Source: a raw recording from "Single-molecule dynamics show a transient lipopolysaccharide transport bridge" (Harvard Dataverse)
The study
The authors image bacteria (inferred to be live Escherichia coli) with one dye-labelled subunit of the LPS transport machine (LptA, B, C, D or E), which carries LPS from the inner to the outer membrane. Fast recordings serve tracking; slower ones serve spot lifetimes.

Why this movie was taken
It is one of many Figure 1 tracking recordings, made to compare how the subunits behave. Here periplasmic LptA is labelled (yellow to white; tag and dye unknown) in untreated cells; the file name suggests exponential growth. TIRF lights only the cell side next to the coverslip. Blue cell bodies come from one inverted phase-contrast still taken about 21 s earlier and repeated in every frame, so they cannot show change and may be slightly offset. No stimulus is recorded. 150 frames, 0.10 s apart, 0 to 15.2 s, the start of a 51 s recording; a spot-rich 30.7 µm crop, 0.080 µm per pixel. Smoothed, static background subtracted, fixed contrast; no bleach or drift correction. Spots can vanish by bleaching, blinking or leaving the lit zone; some may be dye on the glass.

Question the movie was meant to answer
How do single LptA spots behave over time: where are they relative to the cells, do they move or stay put, and how long can each be followed?

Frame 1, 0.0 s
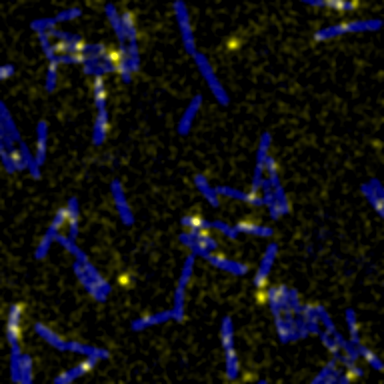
These rod-shaped bacteria, inferred to be E. coli, must keep supplying LPS to the outer leaflet of their outer membrane. From other work, LptB hydrolyses ATP to power LptFG, which pulls LPS out of the inner membrane; LPS then passes through LptC, along periplasmic LptA and into LptD/E, which inserts it at the surface (PMC7237710). LptA has no membrane anchor, so its motion should report its binding state. Free LptA should cover something like a micrometre within a 0.1 s frame interval, about a quarter of a 4 µm rod, and blur, whereas LptA docked between LptC and LptD would be held nearly in place by the outer membrane. The recording probes which behaviour dominates and how long it lasts.

At the start, LptA appears as sparse, separate spots on some cells, along their flanks and near their ends, while many cells show none. Compact spots suggest slow or bound molecules, though one frame cannot establish that, and the brightest may hold several dyes. An elongated signal along one cell in the central cluster could be a moving molecule or unresolved neighbours. Faint diffuse signal over some cells might include mobile LptA. Two bright spots lie well clear of any cell and are probably dye on the glass, useful as immobile references.

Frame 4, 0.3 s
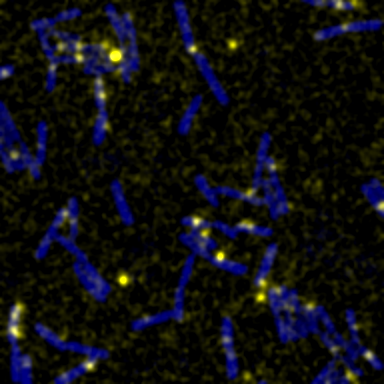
Much of the visible LptA is holding its position: most cell-associated spots stay within about a spot width for 0.3 s, comparable to the two off-cell references. Freely diffusing periplasmic proteins typically cover about a micrometre in 0.1 s, so these molecules are probably bound or strongly confined. Docking into the LptC-to-LptD bridge would explain this, but LptA's position alone cannot identify its partner. The elongated signal in the central cluster also persists in place, favouring several slow, unresolved molecules over one travelling along the cell.

A compact LptA spot becomes clear at 0.3 s where two cells meet end to end, after little or no signal there. A mobile molecule may have been captured, but dye recovery from a dark state could look the same. LptA also brightens in place on a central cell and at the brightest upper-cluster spot, beside which a weaker second spot emerges, without showing where any added signal came from. One spot near the lower-left cell junction shifts roughly 0.3 µm along its cell, more than the jitter of the fixed spots, so either LptA moves slowly there or a second molecule lights up beside it.

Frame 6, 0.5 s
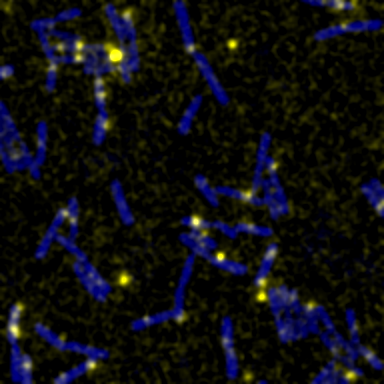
Some LptA molecules stay put while others drop out of view, so the visible population is turning over within 0.2 s. The elongated LptA signal in the central cluster holds through 0.4 s, then falls to a faint remnant at 0.5 s with no matching bright spot nearby. A partial loss fits several molecules of which some disappeared, though one confined molecule that left would look similar. A spot in the left-edge group also fades, over two frames. Release into fast periplasmic diffusion would blur LptA beyond detection, but bleaching, blinking or leaving the lit zone are equally possible.

LptA spots strengthen in place near the end of one central cell and at the junction where two lower cells meet, suggesting capture or dye recovery. Spots on neighbouring cells and both off-cell references persist, so the losses are local. The end-to-end junction spot remains but is dimmer, now followed for at least 0.2 s, consistent with continued binding or confinement.

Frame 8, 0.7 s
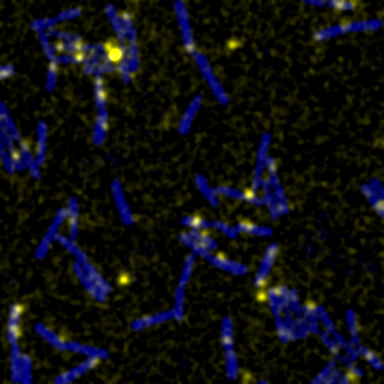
LptA signal returns to places where it had just faded, so some of the earlier losses need not mean a molecule left for good. The elongated LptA signal in the central cluster, nearly gone at 0.5 s, is back on the same stretch of cell at 0.6 s and holds at 0.7 s; the faded spot in the left-edge group also recovers. This corrects the previous reading of lasting turnover: blinking of bound LptA now fits well, although rebinding at the same site remains possible.

The LptA spot near the lower-left cell junction does move: it has advanced about 0.6 µm along its cell since 0.0 s and dims as it goes. That is much slower than free diffusion, so it could be LptA riding on a mobile partner, although neighbouring dyes lighting in turn are not ruled out. Elsewhere, LptA at the meeting point of two lower-central cells disappears by 0.6 s and stays absent, while a bright central spot drops to a weaker level without moving, consistent with losing one of several dyes. On a neighbouring cell, signal spreads along the body at 0.6 s, then becomes compact at 0.7 s, possibly mobile LptA being captured. The end-to-end junction spot has now stayed put for 0.4 s.

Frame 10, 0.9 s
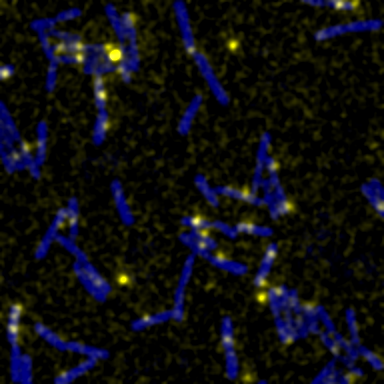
LptA now shows both long holding and local change. The end-to-end junction spot has kept its position for 0.6 s, as have several central spots and both off-cell references, so a stably held population remains the best reading.

In the central clump, LptA brightens again as two compact spots by 0.9 s, at the same two sites it occupied at 0.0 s, so dyes recovering on held molecules explain this better than new capture. A spot does emerge at the lower corner of the triangular cluster, where signal was weak and diffuse at 0.7 s. Mobile LptA being captured, perhaps at a transport bridge, would look like this, but so would a bound dye recovering from a dark state.

On the cell beside that cluster, a bright LptA spot dims and its centre shifts about 0.3 µm along the cell. One of two overlapping dyes going dark explains this as well as slow movement. The slowly moving spot near the lower-left cell junction fades out by 0.9 s. In the left-edge group, one spot weakens as another about 1 µm away brightens; this could be a hop, but nothing links the two molecules.

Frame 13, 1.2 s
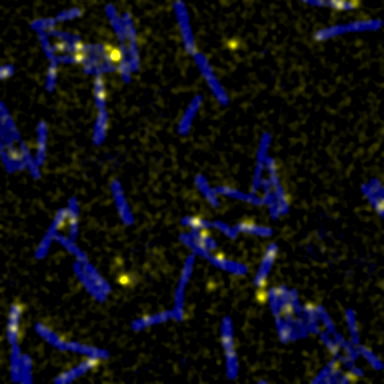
LptA is splitting into long-held and short-lived signals. Bright central spots keep their positions through 1.2 s, so some have now been held for the full 1.2 s of recording, supporting durable binding. By contrast, the end-to-end junction spot drops to near background at 1.0 s, after about 0.7 s in place. LptA on the cell beside the triangular cluster also vanishes within one or two frames, and the new spot at the cluster's lower corner fades over about 0.3 s without visibly moving away, while the spot near the cluster's apex only dips. Release into fast periplasmic diffusion could cause these losses, but bleaching or blinking explains them equally well: a weaker off-cell dye, in place since 0.0 s, is also lost by 1.2 s.

The paired signals in the central clump dim and then partly return at the same sites, as expected if bound LptA carries a blinking dye. LptA reappears at the lower-left cell junction, near where the moving spot faded, and a new spot emerges within the lower-right cluster. A weak spot also strengthens well away from any cell, so sudden appearance alone is not evidence of capture at a transport bridge.

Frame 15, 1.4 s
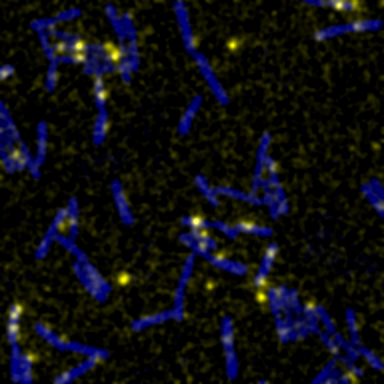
Durable and brief LptA signals separate further here. The main central and upper-cluster spots keep their positions to 1.4 s, lengthening the hold at some sites to the full 1.4 s, as expected for LptA confined at a bridge or other slow partner. By contrast, LptA that had just emerged within the lower-right cluster is gone by 1.3 s, and the new signal at the lower-left cell junction fades over two frames. Brief encounters with a binding site could do this, but so could blinking: a weak off-cell spot also disappears by 1.3 s.

The brightest upper-cluster LptA spot dims in place while its close neighbour stays steady and another spot about 3 µm away in the cluster strengthens. Independent dye fluctuations explain this without LptA passing between sites. One signal in the central clump dips slightly at 1.3 s and returns at the same place, again favouring blinking of a held molecule.

LptA newly appears along the upper-right cell at 1.3 s and stays put at 1.4 s, possibly a capture, though its arrival is not visible.

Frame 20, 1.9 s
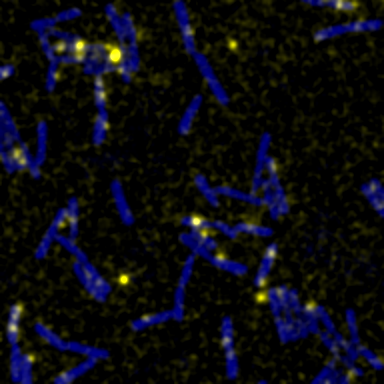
LptA at the most stable sites keeps its place, taking the longest holds to 1.9 s. The main central spot and its close neighbour stay put, as expected for LptA confined at a bridge or another slow partner. The lower signal in the same clump weakens at 1.6 s and is absent from 1.7 to 1.9 s, longer than its earlier brief dips. Bleaching, release or a longer dark state could all explain that loss.

On the adjacent cell, the elongated LptA signal loses one end at about 1.5 s, leaving a compact spot about 0.5 µm from the lost part; it peaks at 1.8 s and drops to about half at 1.9 s without moving. The stretched shape therefore came from two neighbouring molecules, one of which went out while the other stayed.

The brightest upper-cluster LptA spot strengthens in place at 1.7 s and again at 1.9 s as its neighbour fluctuates, reversing its earlier dimming. Dye recovery or extra LptA joining could do this, with no visible transfer. A weak off-cell spot is gone by 1.5 s, so brief appearances still cannot be equated with binding.

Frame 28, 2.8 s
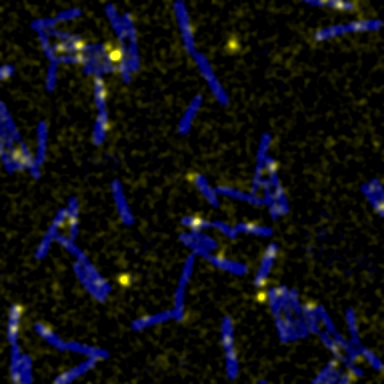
LptA at the steadiest sites remains held, extending the longest followed positions to 2.8 s. The main central spot, the brightest upper-cluster spot and signals along the cell below that cluster all stay in place, as expected for LptA locked into a bridge or another slow complex, though dye stuck to the glass beneath a cell would look the same.

Beside the main central spot, LptA's close neighbour holds from the start to 2.5 s, then goes out within a frame or two and stays absent to 2.8 s, without a visible path away. Release and bleaching both fit. On the cell to its side, the spot that halved at 1.9 s recovers within a frame at the same place and stays compact to 2.8 s, so that dimming was a blink or fluctuation rather than a departure.

New signal appears at 2.5 s just beyond a central cell's pole and stays to 2.8 s. It may be LptA captured at the pole, but it sits slightly outside the earlier cell outline, so dye on the glass is possible.

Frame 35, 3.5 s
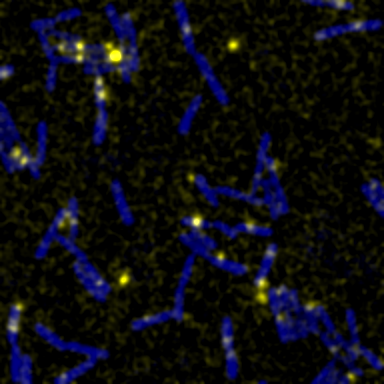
LptA at the steadiest sites stays held, stretching the longest holds to 3.5 s, while one long-lived signal ends abruptly. On the cell below the upper cluster, the lower LptA spot has been visible at the same site from 0.0 s through 3.4 s, then drops to near background at 3.5 s; its companion on that cell stays in place. Loss within one frame and without visible travel fits release into fast diffusion, but equally bleaching or blinking of a single dye.

In the left-edge group, a third LptA spot lights up at 2.9 s near the tip of the group, holds for about half a second and is gone by 3.5 s, a dwell far shorter than that of its neighbours. The signal that was blended at 2.8 s resolves into two compact spots by 3.5 s, probably two confined molecules with unequal dye output. The LptA signal beyond the central cell's pole fluctuates but remains nearby, now followed for about 1 s, so it is no passing molecule, although glass-bound dye is still possible. At a lower-right pole, LptA brightens as its neighbour just outside the cell dims at 3.5 s; both remain visible, so no transfer is shown.

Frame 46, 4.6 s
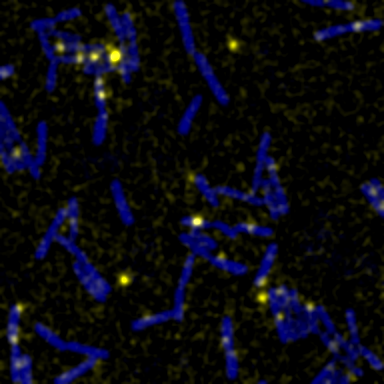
LptA at the steadiest sites remains confined, extending the longest holds to 4.6 s, while shorter-lived signals come and go around them. The main central spot and the brightest upper-cluster spot keep their positions. If these are bridge-docked molecules, they stay bound for seconds, although several overlapping dyes could make one site outlast any single molecule.

In the upper cluster, one of two neighbouring LptA spots is present at 3.7 s and gone by 3.9 s, while the other stays. Another spot emerges at 4.6 s about 1 µm from the one that stayed and 1.7 µm from the brightest, where there was little signal at 4.4 s: possible capture or dye recovery, with no visible arrival. On a short central cell, LptA near one end, held since about 0.5 s, is lost at 3.9 s after some 3.4 s in place. In the left-edge group, one of the two resolved spots is lost by 4.6 s.

On the cell below the upper cluster, a signal shows from 4.0 to 4.3 s about 0.8 µm from the held companion. It lies nearly 2 µm from the spot lost at 3.5 s, which stays dark, so that loss has not proved to be a blink. The signal beyond the central cell's pole persists, now for about 2.1 s.

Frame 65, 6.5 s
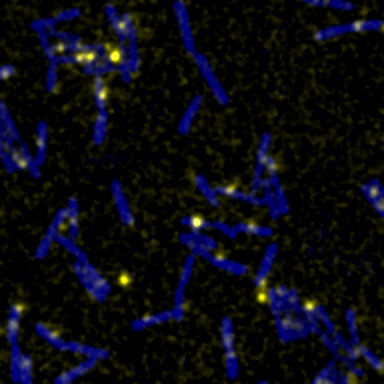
LptA at the steadiest sites stays confined, taking the longest holds to 6.5 s: the main central spot, the brightest upper-cluster spot and the companion on the cell below it keep their places. This still fits docking in a bridge, but one off-cell reference, steady for 6 s, goes out at 6.0 to 6.1 s. Since that dye is probably on the glass, sudden loss can occur without any LptA unbinding, so spot lifetimes give only a lower limit on binding.

In the upper cluster, the LptA spot that emerged at 4.6 s lasts about a second and is lost at 5.6 s; signal returns from about 6.2 s some 0.4 µm away. Slow movement or another molecule could explain the offset; simple blinking in place does less well.

LptA flares on a lower-left cell at 5.5 s, falls to about half after 0.3 s and then holds that level in place to 6.5 s. A one-step drop fits two dyes at a site, one going out while the other LptA stays bound. New LptA signal appears mid-cell on a central rod at 6.5 s, while the signal beyond the neighbouring pole weakens at 6.4 s after about 3.8 s.

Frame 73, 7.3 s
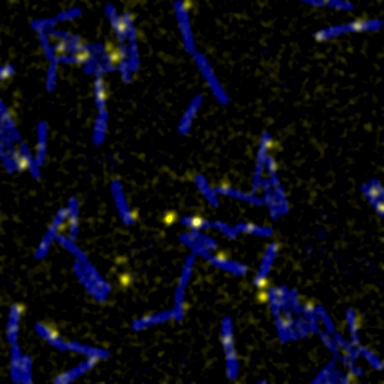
LptA at the main central site stays confined, extending its longest hold to 7.3 s, but the brightest upper-cluster site loses most of its signal. That site is strong through 7.0 s, then falls at 7.1 and again at 7.3 s without moving. A two-step drop fits several LptA dyes at one site going out in turn, so its earlier long hold need not belong to one molecule; unbinding, bleaching and blinking remain open. The remaining off-cell reference dims to less than half at 7.2 s and mostly recovers in place at 7.3 s, showing that a fixed dye can fluctuate this much.

Below that cluster, LptA appears about 1.4 µm along the cell from the held companion at 6.9 to 7.0 s, then is lost, and LptA on a lower-left cell flares only at 7.1 to 7.2 s. Both could be brief encounters. Near the tip of the triangular cluster a spot emerges at 7.2 s, and weak signal at an isolated rod's pole emerges by 6.9 s and persists, suggesting capture. A bright spot arriving off-cell at 7.3 s again shows that appearance alone is not docking.

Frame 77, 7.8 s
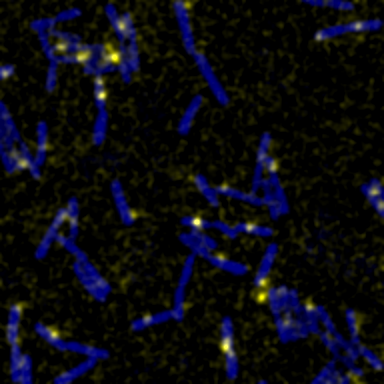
LptA on the isolated lower-central rod changes most. A weak signal near mid-cell is stretched along the axis by 7.5 s, then becomes a bright, compact spot by 7.7 s, centred about 0.5 µm from where it began, and stays there at 7.8 s. A second LptA captured beside the first, perhaps at another transport bridge, would look like this. So would a nearby bound dye recovering, or one molecule moving slowly before stopping; the brightening makes movement alone less likely.

The main central LptA site remains confined, now for 7.8 s, and the signal at the isolated rod's pole has lasted roughly 0.9 s. At the apex of the triangular cluster, LptA persists through 7.7 s and is lost by 7.8 s without visible travel, so release, bleaching and blinking all fit.

Off the cells, the bright newcomer at 7.3 s is gone by 7.4 s, probably a passing or briefly stuck dye, while the remaining reference dims in place to a faint remnant by 7.8 s. Similar losses therefore happen without a transport bridge.

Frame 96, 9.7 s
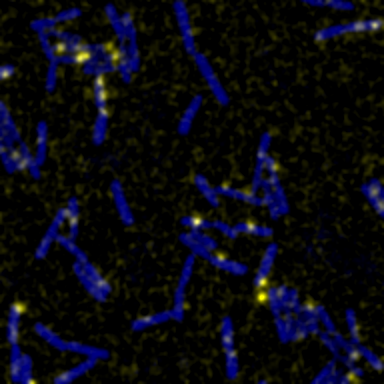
LptA on the rod beside the triangular cluster moves, the clearest travel so far. A compact spot appears at 8.0 s close to the cluster, stays for about 0.3 s, then shifts along the rod frame by frame, passing through intermediate positions, to stop about 0.9 µm away by 8.7 to 8.9 s before fading. Two fixed dyes trading brightness would show two peaks, not a single travelling one. This is far slower than free periplasmic LptA, so the molecule is probably attached to something mobile, perhaps LptC in the inner membrane before a bridge to LptD is complete.

Most other LptA stays confined. The main central site has held for 9.7 s, and the lower-left spot that dropped to half at 5.7 s lasts to about 9.4 s. On the isolated lower-central rod, the compact signal seen from 7.7 s stays in place to 9.3 s, then is lost by 9.4 s; release, bleaching and blinking all fit.

On the cell below the upper cluster, LptA appears at 8.2 s about 1.9 µm from the held companion; from 9.0 s a second spot returns 1.4 µm away, where LptA flashed at 6.9 s, and stays as the first fades. The signal at the isolated rod's pole is gone by 8.1 s. The off-cell reference, dark at 8.0 to 8.3 s, returns in place until 8.9 s, so reappearance at one site does not require LptA rebinding.

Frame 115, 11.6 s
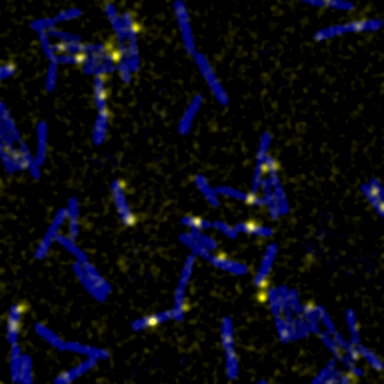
LptA is showing up at new sites and then holding there, while the main central site stays confined for 11.6 s. On the cell that ends at the lower-central corner, weak signal through 9.9 s gives way by 10.1 s to a bright, compact spot about 0.5 µm away, which stays put to 11.6 s. A molecule captured from the fast periplasmic pool would look like this; a nearby bound dye recovering would too, since no arrival is visible.

An isolated rod gains LptA at one pole by 11.0 s, which holds, and by 11.6 s also at the other pole, where weak signal had sat around 7 s. Two independent captures are plausible, as the first spot remains when the second appears. On the cell below the upper cluster, the LptA nearest the cluster, held since 0.0 s, is lost at 9.9 s, while the companion and the spot 1.4 µm from it stay.

On the rod beside the triangular cluster, two LptA spots strengthen by 10.3 s and are both gone by 11.0 s; one returns near its old site at 11.6 s. Blinking or reoccupation fits, so that gap cannot be counted as an unbound period.

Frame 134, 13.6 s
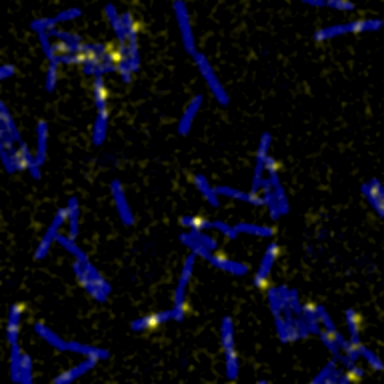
LptA at the steadiest sites remains confined while other molecules drop out and reappear around them. The biggest loss is on the cell beside the main central site: the spot left when the elongated signal shortened at 1.5 s, in place since 0.0 s, is still bright at 11.8 s and gone by 11.9 s, apart from a brief flicker at 12.2 s. Nearly 12 s in one place followed by a loss within a frame or two fits a long-docked LptA whose dye finally bleached, or its release. The main central site has now lasted 13.6 s, and the spot on the cell ending at the lower-central corner about 3.5 s, well beyond a passing encounter. On the isolated rod, LptA at one pole is lost by 11.9 s, whereas the other holds to 13.3 s and is gone by 13.6 s. These separate endings fit independent binding sites, or simply independent bleaching.

Below the main central site, LptA flares at 12.2 s about 1 µm from a held neighbour, vanishes by 12.6 s, and returns weakly at the same place at 13.3 s. Blinking of one bound molecule or reoccupation of a bridge fits better than wandering LptA.

Near a lower-right pole, the dye just outside the cell, steady since 0.0 s, disappears by 13.6 s while the polar spot remains. LptA then shows at that rod's opposite pole, nearly 4 µm from the lost dye, with no visible path linking them. In the lower-right cluster, LptA emerges by 12.6 s and stays put, possibly captured.

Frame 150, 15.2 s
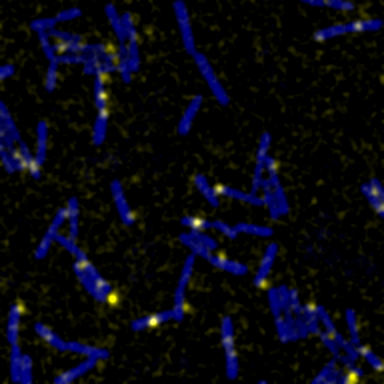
LptA stays confined at the steadiest sites to the end: the main central spot has held its place for all 15.2 s, and the spot on the cell ending at the lower-central corner for about 5.1 s. If these are transport bridges, LptA can remain docked for seconds, although overlapping molecules or glass-bound dye could also last this long.

In the upper cluster, the brightest LptA site brightens at 13.9 s, drops sharply by 14.1 s and stays low. About 2.8 µm away in the same cluster, another LptA spot, held since 0.0 s, is also lost at 14.1 s; two such losses so close together may be chance. On the cell below, LptA about 1.4 µm from the held companion has stayed in place since it returned at 9.0 s, so that site has now been occupied, or its dye lit, for about 6 s. Below the main central spot, the repeated flare returns at 13.9 s and is gone by 14.1 s, favouring blinking or reoccupation there.

A bright spot appears by 14.9 s and brightens by 15.2 s near a lower-left cell pole, but just outside the outline, so glass-bound dye remains possible. Throughout, LptA alternates between lasting confinement and brief visibility; fast free LptA would blur out, so exchange with that pool is inferred, not seen.

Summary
LPS reaches the outer membrane through a periplasmic bridge in which, from other work, LptA links LptC to LptD while LptB's ATP hydrolysis drives transport (PMC7237710). In this movie LptA appears as sparse spots on some rods, about thirty times denser over cells than off them, so most are not dye on the glass. Most keep their place, as expected if LptA is docked or otherwise confined. Seven cell-associated sites, including the main central spot, are lit throughout, from 0 to 15.2 s. Other signals last about a second or less: the end-to-end junction spot holds about 0.7 s and is lost at 1.0 s. The brightest upper-cluster site falls in two steps at 7.1 and 7.3 s, so it probably held several dyes. New spots keep appearing and then staying, as on the cell ending at the lower-central corner from 10.1 s, yet the number visible per frame falls by about 40%, so losses, probably including bleaching, outpace arrivals. Some losses are followed by return at the same site, by blinking or reoccupation. Exchange with a free LptA pool is plausible but not seen.

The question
The movie answers this partly. Position and motion are fairly clear: LptA spots sit along flanks, near poles and at cell junctions, and the typical spot shifts no more in 0.5 s than in 0.1 s (about 0.07 µm, as for dye off the cells). A second LptA recording gives the same, and labelled LptD also stays put, whereas labelled LptC in another recording roughly doubles its displacement, from 0.12 to 0.22 µm, so this kind of tracking can detect movement. Only about one followed spot in fifteen ends more than 0.4 µm from its start, some because neighbours overlap. Visible duration runs from a frame or two to at least 15.2 s, where the recording shown ends. Binding time is not resolved: spots on and off cells have the same median duration (about 0.5 s), fixed dyes go out (6.1 s) or return after darkness (8.4 s), several dyes may share a site, and fast LptA would blur out.

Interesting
1. LptA sometimes moves slowly while staying compact: about 0.9 µm along the rod beside the triangular cluster from 8.0 to 8.8 s, and probably along a lower-left cell from 0 to 0.8 s. It might be LptA attached to LptC in the inner membrane but not yet to LptD. The first movement is fairly sure, its cause is not. Two-colour tracking of LptA with LptC or LptD would test it.

2. LptA returns to particular sites, for example 1.4 µm from the held companion below the upper cluster (6.9 s, then from 9.0 s to the end) and below the main central spot (12.2, 13.3 and 13.9 s). Long-lived bridges might be refilled by new LptA. Low confidence, because a fixed off-cell dye also returned. Dye kinetics measured in fixed cells would help.

3. The short isolated rod near the top centre shows no clear spot at any time, while other rods carry several. Bridge number or LptA labelling may differ between cells. The contrast is sure; its cause is not, since only the glass-facing side is seen. Total LptA counts per cell, with a membrane marker, would help.

